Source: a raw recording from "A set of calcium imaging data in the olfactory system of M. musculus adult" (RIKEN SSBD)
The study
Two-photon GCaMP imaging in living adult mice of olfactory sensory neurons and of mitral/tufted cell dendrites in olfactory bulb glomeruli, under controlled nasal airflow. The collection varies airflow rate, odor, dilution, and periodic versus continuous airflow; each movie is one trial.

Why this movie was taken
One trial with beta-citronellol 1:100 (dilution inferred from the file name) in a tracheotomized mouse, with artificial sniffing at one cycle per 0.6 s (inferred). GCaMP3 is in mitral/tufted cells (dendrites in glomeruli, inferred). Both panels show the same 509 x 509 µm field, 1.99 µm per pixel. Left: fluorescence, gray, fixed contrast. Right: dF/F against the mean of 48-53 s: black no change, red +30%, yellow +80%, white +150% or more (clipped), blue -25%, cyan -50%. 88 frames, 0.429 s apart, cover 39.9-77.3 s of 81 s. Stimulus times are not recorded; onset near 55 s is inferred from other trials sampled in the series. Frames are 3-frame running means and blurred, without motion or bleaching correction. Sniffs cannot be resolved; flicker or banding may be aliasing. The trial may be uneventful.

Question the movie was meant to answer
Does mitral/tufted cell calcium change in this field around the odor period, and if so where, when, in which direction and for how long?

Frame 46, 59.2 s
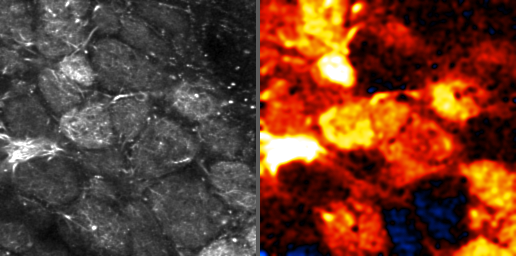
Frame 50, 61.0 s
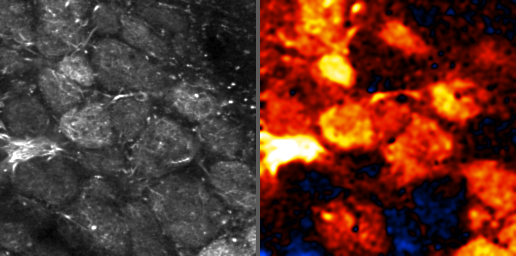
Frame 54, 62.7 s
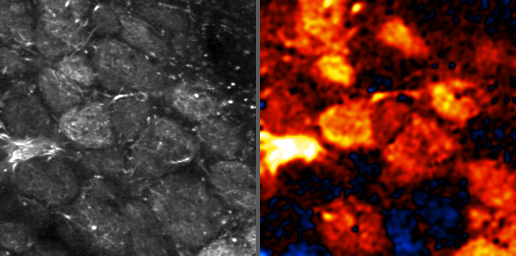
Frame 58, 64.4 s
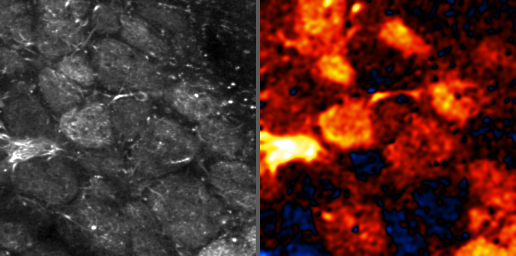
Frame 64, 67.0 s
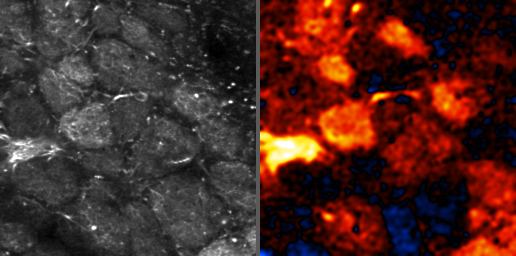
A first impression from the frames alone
Slowly recruited glomerulus reaches its maximum just after the other channels shut off. Frames: its tufts are almost silent when most glomeruli respond, climb over several seconds to a plateau near 50%, waver to about 40% at 67.8 s, rise to about 54% at 68.7-69.1 s while most others collapse, and fade only by about 77 s. Established: glutamate input to some glomeruli builds slowly or outlasts the odor. Inference: slow ligand arrival or clearance explains the late start and end, but the extra rise at the shared collapse suggests release from inhibition by other glomeruli. The overshoot is only slightly above the plateau and needs repeats.

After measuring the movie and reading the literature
One smell channel starts and stops seconds late
In one trial with a mouse smelling citronellol, one of 15 measured patches in the olfactory bulb switched on one to two seconds late and stayed active for seconds after the others stopped; it also rose slightly at the end, but one trial cannot show that the others' silence caused this.

What would decide the cause could not be tested: there is one trial, no other movie, and no sensory-input recording. What follows separates what is seen from what is inferred.

Seen. Most of the field switches on near 55.3 s, adapts, and collapses together after 67 s. One of 15 responding regions measured, an elongated glomerulus near the top, is the exception: it alone peaks after 59 s and it alone rises during the collapse. It was nearly silent at the population peak (0.07 against 1.37 at 56.2 s), climbed to a plateau near 0.56, reached 0.67 at 68.7-69.1 s as pooled responders fell to zero, and faded by about 77 s. It is late at both ends, by roughly one to two and a half seconds at onset and about three at half-decay, depending on the criterion. Drift, repeated frames and saturation do not explain it, and a three-frame average shifts edges by under a second. The dF/F baseline comes from 48-53 s and the excerpt covers the whole response.

Inferred. The simplest account is input that starts late and ends near 69.4 s. A drive ending with everyone else's cannot give the late maximum unless strong inhibition is added, and then it still misses it. With prolonged input, a maximum after the shut-off needs no special event. A second glomerulus has a milder late start and late end but falls during the collapse.

Undecided. Is the small extra rise a release from inhibition? Against: part of it is recovery from a dip whose low point, at 66.1 s, precedes the collapse; a free fit gives the release term the wrong sign; and single plateau frames are about as tall once averaging is lightly undone. For: two-frame means of the crest exceed every plateau pair, surrogate probabilities are 0.016-0.065, the delayed-input model under-predicts the crest, a model with weak inhibition ties it, and one suppressed glomerulus rises slightly above baseline at the same time. Sniffs aliased by the slow scan add fluctuations near 0.62 Hz. The crest is therefore marginal and its cause unknown.

The nearest paper opened, PMC8059884, already reports slowly building and outlasting glutamate inputs that differ among glomeruli, with mitral/tufted calcium following them and little sign of lateral suppression. Only the crest at the collapse would be new. The likely source paper was not available, so its Figure S4 remains unchecked.

Repeats of this odor, with sensory-axon calcium or glutamate at the same glomerulus, would decide: if the input itself crests at 69 s, no release is needed.

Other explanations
1. Release from inhibition added to prolonged input (about 0.2). For: the crest coincides with the end of the collapse, involves all four quartiles, and is marginally above plateau fluctuation (P 0.016-0.065). A model with onset fixed at 55.2 s, offset 69.1 s and k = 0.14 ties on BIC (-339.7 against -340.6). One suppressed glomerulus (1 tested for this) goes from -0.04 to +0.05 at 68.7 s (baseline SD 0.016, max 0.03). Against: the free fit gives no inhibition; part of the rise is recovery from a dip whose low point (66.1 s) precedes the collapse.
2. Inhibition alone, drive ending at 67.2 s (about 0.05). Reproduces the slow climb and a late crest (k = 0.54), with better onset error than the delayed drive (0.037 against 0.042), but worse overall (BIC -317.9) and 0.53 against 0.67 at 69.1 s.
3. Slow kinetics only, input ending at 67.2 s (under 0.02). BIC -291.5; predicts 0.43 at 69.1 s.
4. Aliased sniff modulation contributes to the crest (plausible, not separable). Responding regions have a spectral peak near 0.62 Hz, close to the 0.67 Hz alias; it is weaker here. It cannot make the slow envelope.
5. Motion, saturation or neuropil: not supported. Bleaching and focus were not tested separately, but the trace returns to baseline by 77 s.

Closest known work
Nearest, PMC8059884 (opened, passages): iGluSnFR on mouse M/T dendrites. Same: glomerulus- and odor-specific slow facilitating rises, prolonged decay after offset, slowly increasing responses in weakly responsive glomeruli at high concentration, M/T calcium following glutamate, little evidence for lateral suppression. Differs: other odorants, mostly 2-4 s presentations, and no peak tied to the shut-off of neighbours in the passages read. Left as new: only the possible small crest at the collapse, in one glomerulus and one trial.
PMC13684750 (opened, passages), preprint: nasal metabolites give delayed, weakly sniff-modulated input. Differs: esters, aldehydes and alcohols linked to acids; delays about 50-200 ms, not seconds; awake mice.
PMC3610170 (opened, passages): M/T GCaMP2; apparent offset responses can come from sniff bursts in awake mice. Sniffing here is artificial (inferred).
PMC6367436 (opened by keyword, no match): abstract says strong lateral inhibition is scarce.
PMC11908152 (opened by keyword, no match): glomerular normalisation model, abstract only.

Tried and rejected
Drift, duplicated frames, saturation: no. Neuropil bleed as source of the crest: the surround falls while the region rises. Region choice: others agree. Full ring subtraction raises the crest but drives early frames to -0.13, so it was not used. Three-frame averaging: a step stays flat-topped and its edges spread only about 0.9 s, so averaging cannot make the late start, crest or tail. My own earlier statement that the crest equals earlier plateau peaks: true for single frames at light regularisation only, not for two-frame means, so withdrawn. Surrogates rest on 14 plateau frames, model fits ignore residual autocorrelation, and pixels in the onset/offset correlation are not independent and include a few at the edge of this glomerulus; it is not counted as a test.

